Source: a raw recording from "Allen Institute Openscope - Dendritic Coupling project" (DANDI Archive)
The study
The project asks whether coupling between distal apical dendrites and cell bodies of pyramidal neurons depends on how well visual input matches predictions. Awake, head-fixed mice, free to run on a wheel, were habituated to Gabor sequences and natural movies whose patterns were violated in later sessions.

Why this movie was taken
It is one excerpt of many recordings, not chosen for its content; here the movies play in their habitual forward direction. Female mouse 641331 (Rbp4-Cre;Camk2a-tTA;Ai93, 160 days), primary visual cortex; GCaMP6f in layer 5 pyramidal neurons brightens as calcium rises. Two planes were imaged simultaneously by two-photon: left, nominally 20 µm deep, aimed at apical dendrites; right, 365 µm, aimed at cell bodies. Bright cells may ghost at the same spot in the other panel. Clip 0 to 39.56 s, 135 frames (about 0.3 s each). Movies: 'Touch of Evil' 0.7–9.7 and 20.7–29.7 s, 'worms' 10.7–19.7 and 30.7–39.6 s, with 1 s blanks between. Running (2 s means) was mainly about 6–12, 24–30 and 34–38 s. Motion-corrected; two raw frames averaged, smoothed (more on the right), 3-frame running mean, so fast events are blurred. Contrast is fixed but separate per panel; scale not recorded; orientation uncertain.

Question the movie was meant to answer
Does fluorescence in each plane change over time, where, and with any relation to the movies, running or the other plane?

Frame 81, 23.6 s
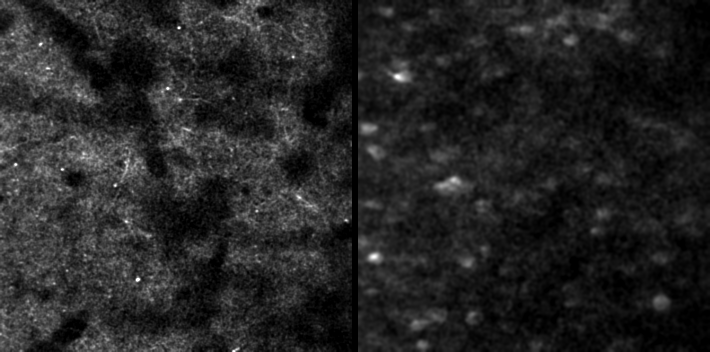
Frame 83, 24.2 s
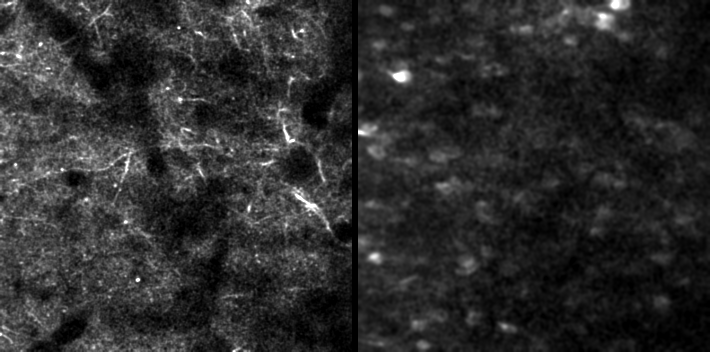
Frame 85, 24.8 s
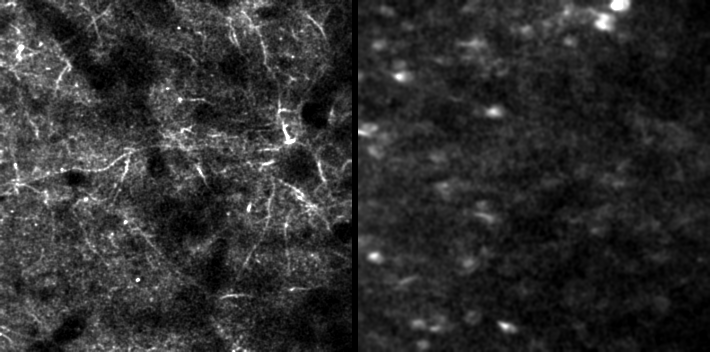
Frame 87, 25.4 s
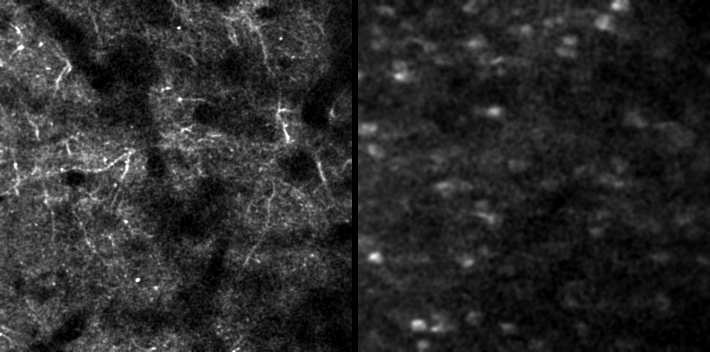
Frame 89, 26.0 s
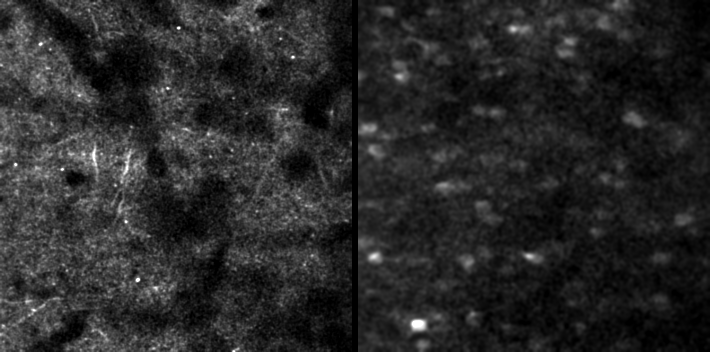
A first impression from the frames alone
The wide tuft activation may sweep laterally across the plane instead of igniting everywhere at once. Seen: a few segments on both sides are faint at 23.6 s. At 24.2 s the strongest signal is in the thick oblique dendrite and the branch beside the round vessel. At 24.8 s both halves of the plane are lit, and the thick dendrite is already dimmer. By 25.4 s the upper and middle processes on the far side are among the brightest, and at 26.0 s the clearest survivors lie on that far side, two of them near-parallel short limbs. Notes 9-11 describe staggered branches but do not consider a spatial order. Inference: the sweep could reflect spreading neuromodulatory or feedback drive, sequential recruitment of neurons, or a tilted axial shift of the tissue at running onset that moves the in-focus zone across the field. A single event with a 3-frame mean cannot distinguish these.

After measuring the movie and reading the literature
Tuft flash starts broadly, ends later on left
In one burst as a mouse began running, the first layer 5 dendrites lit up equally on both sides of the field, while late joiners and late faders were mostly on the left, so there is a sideways imbalance but no sign of a front crossing the tissue.

Tests that cannot be run or came out against my reading come first. Local depth cannot be measured, so a tilt of the tissue is not excluded. The clip holds one wide event and none of four other movies has one, so order cannot be replicated. And late joiners are unevenly placed: of the latest quarter of dendrite pieces to light, 25 lie left and 6 right (block permutation p = 0.0012, a post hoc test).

The event itself is sound. As the mouse began to run at about 24 s, bright dendrite pixels rose from a median of 65 to about 3,100. The first reader's segments behave as described: the thick right dendrite rises at 23.85 s and is at half-decay by 25.00 s, while a left limb rises at 24.43 s and lasts to 26.65 s.

Is this a sweep? A moving front should shift the first responders. It does not: the earliest quarter of 125 pieces is 15 left and 16 right, bright pixels appear on both sides in the same frames, neither half has an internal gradient, and neither neuropil nor cell bodies show lateral order. Left limb 1 is among the first lit and the last to fade. A block-level test would find a 0.4 s sweep in 87% of trials and found none for onset (p = 0.15); it would miss most 0.2 s sweeps, and the stricter cluster test is too weak to judge.

What remains is an imbalance. Besides the late joiners, the right half decays 0.33 s earlier (block p = 0.010; cluster p = 0.019, 0.026, 0.175), and background fluorescence agrees. Saturation does not explain it, and frame averaging treats both sides alike. Most larger time-course groups include both halves, and within groups onset is unrelated to position.

The best reading, an inference, is shared ignition of many neurons followed by tree-specific late activity, with more late trees sampled on the left. A true regional difference is the main rival. Motion is less favoured but open: in-plane shifts are at most 0.2 px, yet during the event the structural match falls below other running bouts, in roughly the order of the brightness; activity itself could cause this. The smaller 35-36 s event has the opposite sign, as do some events elsewhere.

Running is only associated: other bouts gave at most 300 and 631 bright pixels, and the same film scene earlier 189. PMC6974354, the nearest paper opened, already shows tuft-wide signals, between-neuron differences and locomotion effects. The record reports none of this, and no dataset paper was found.

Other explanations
(1) A real regional difference, with late recruitment and longer activity on the left: about 22%. For: checks (2 of 3 cuts), 31, 32. Against: one event, the third cut p = 0.175, opposite sign at 36 s, and whole-trace neuropil L/R lag only 0.06 s, equal to the 0-11 s period.

(2) Travelling front (feedback or neuromodulator): about 9%. For: right onset 0.15 s earlier in median, late risers left. Against: earliest quarter 15 L / 16 R, no within-half gradient, no neuropil or soma order. Not excluded: crossing in under about 0.3 s; and the cluster-level test alone is too weak to reject a 0.4 s sweep.

(3) Tilted axial shift at running onset: about 7%. For: inactive pixels lose correlation with their still-state template in all three tiles during the event, to 0.888 left, 0.865 middle and 0.845 right, below the other running bouts (about 0.92, 0.88-0.89, 0.90); the left minimum is about a frame later than the middle one and the right recovers first, i.e. the same order as the brightness. Against: the dip coincides with the brightness peak, and unresolved activity also lowers it; later in the run, values return to those of other bouts. The decisive z-stack test cannot be run here.

(4) Crosstalk from the soma plane: unlikely; same-pixel peak correlation 0.14, branch-shaped signals.

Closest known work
Nearest paper opened: PMC6974354 (passages): V1 L5 tufts in awake mice; sibling branches r = 0.92, a branch of a different neuron shown as a separate trace, locomotion raises tuft activity. Same: compartment, area, GCaMP6, running. Differs: sparse single neurons; the passages read give no spatial order over a population. Left as new: only the left-right imbalance of late recruitment and decay in one event.
PMC5519560 (passages): V1 L2/3 neuropil coherent to at least 200 um; correlation, not latency.
PMC5604087 (passages): epileptiform events in Ai93 lines; 0 of 11 Rbp4;Camk2a;Ai93 mice with intact Cre conditionality, 4 of 4 with germline recombination. Those are brief and recur at 0.1-0.5 Hz; this one lasts about 2 s, occurs once in the clip and is staggered. Genotype of this mouse for recombination is unknown.
PMC8632658 (passages): averaged voltage/calcium responses in barrel cortex; no tuft sweep in what I read.
PMC10238096 and PMC11281783 (not opened): neuromodulatory axons carry movement-state signals; not tufts.
PMC11784861 (not opened): touch-evoked travelling waves in barrel cortex by two-photon imaging; different area and stimulus.

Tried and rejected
Piece-level regression as proof of a sweep: rejected because branches of one tree are not independent; blocks and clusters used instead. Cluster-level null for onset as proof of no sweep: rejected, power only 10-33% at 0.4 s. Piece-level signs in the other events: same non-independence. Removing pieces decaying after 26 s: decay trend remains (-0.24 s per 300 px, p = 0.003), onset p = 0.07. Saturation as the cause: rejected, unsaturated pieces agree. The 3-frame mean and frame pairing blur but apply equally to both sides, so cannot by themselves make a left-right order (inference); they do hide fast fronts. Segments were chosen by peak brightness within frames 80-92 and times sought near it, so slow or later events are excluded. Template correlation as a z measure: contaminated by activity. The 39.6 s excerpt has one wide event, which prevents replication.

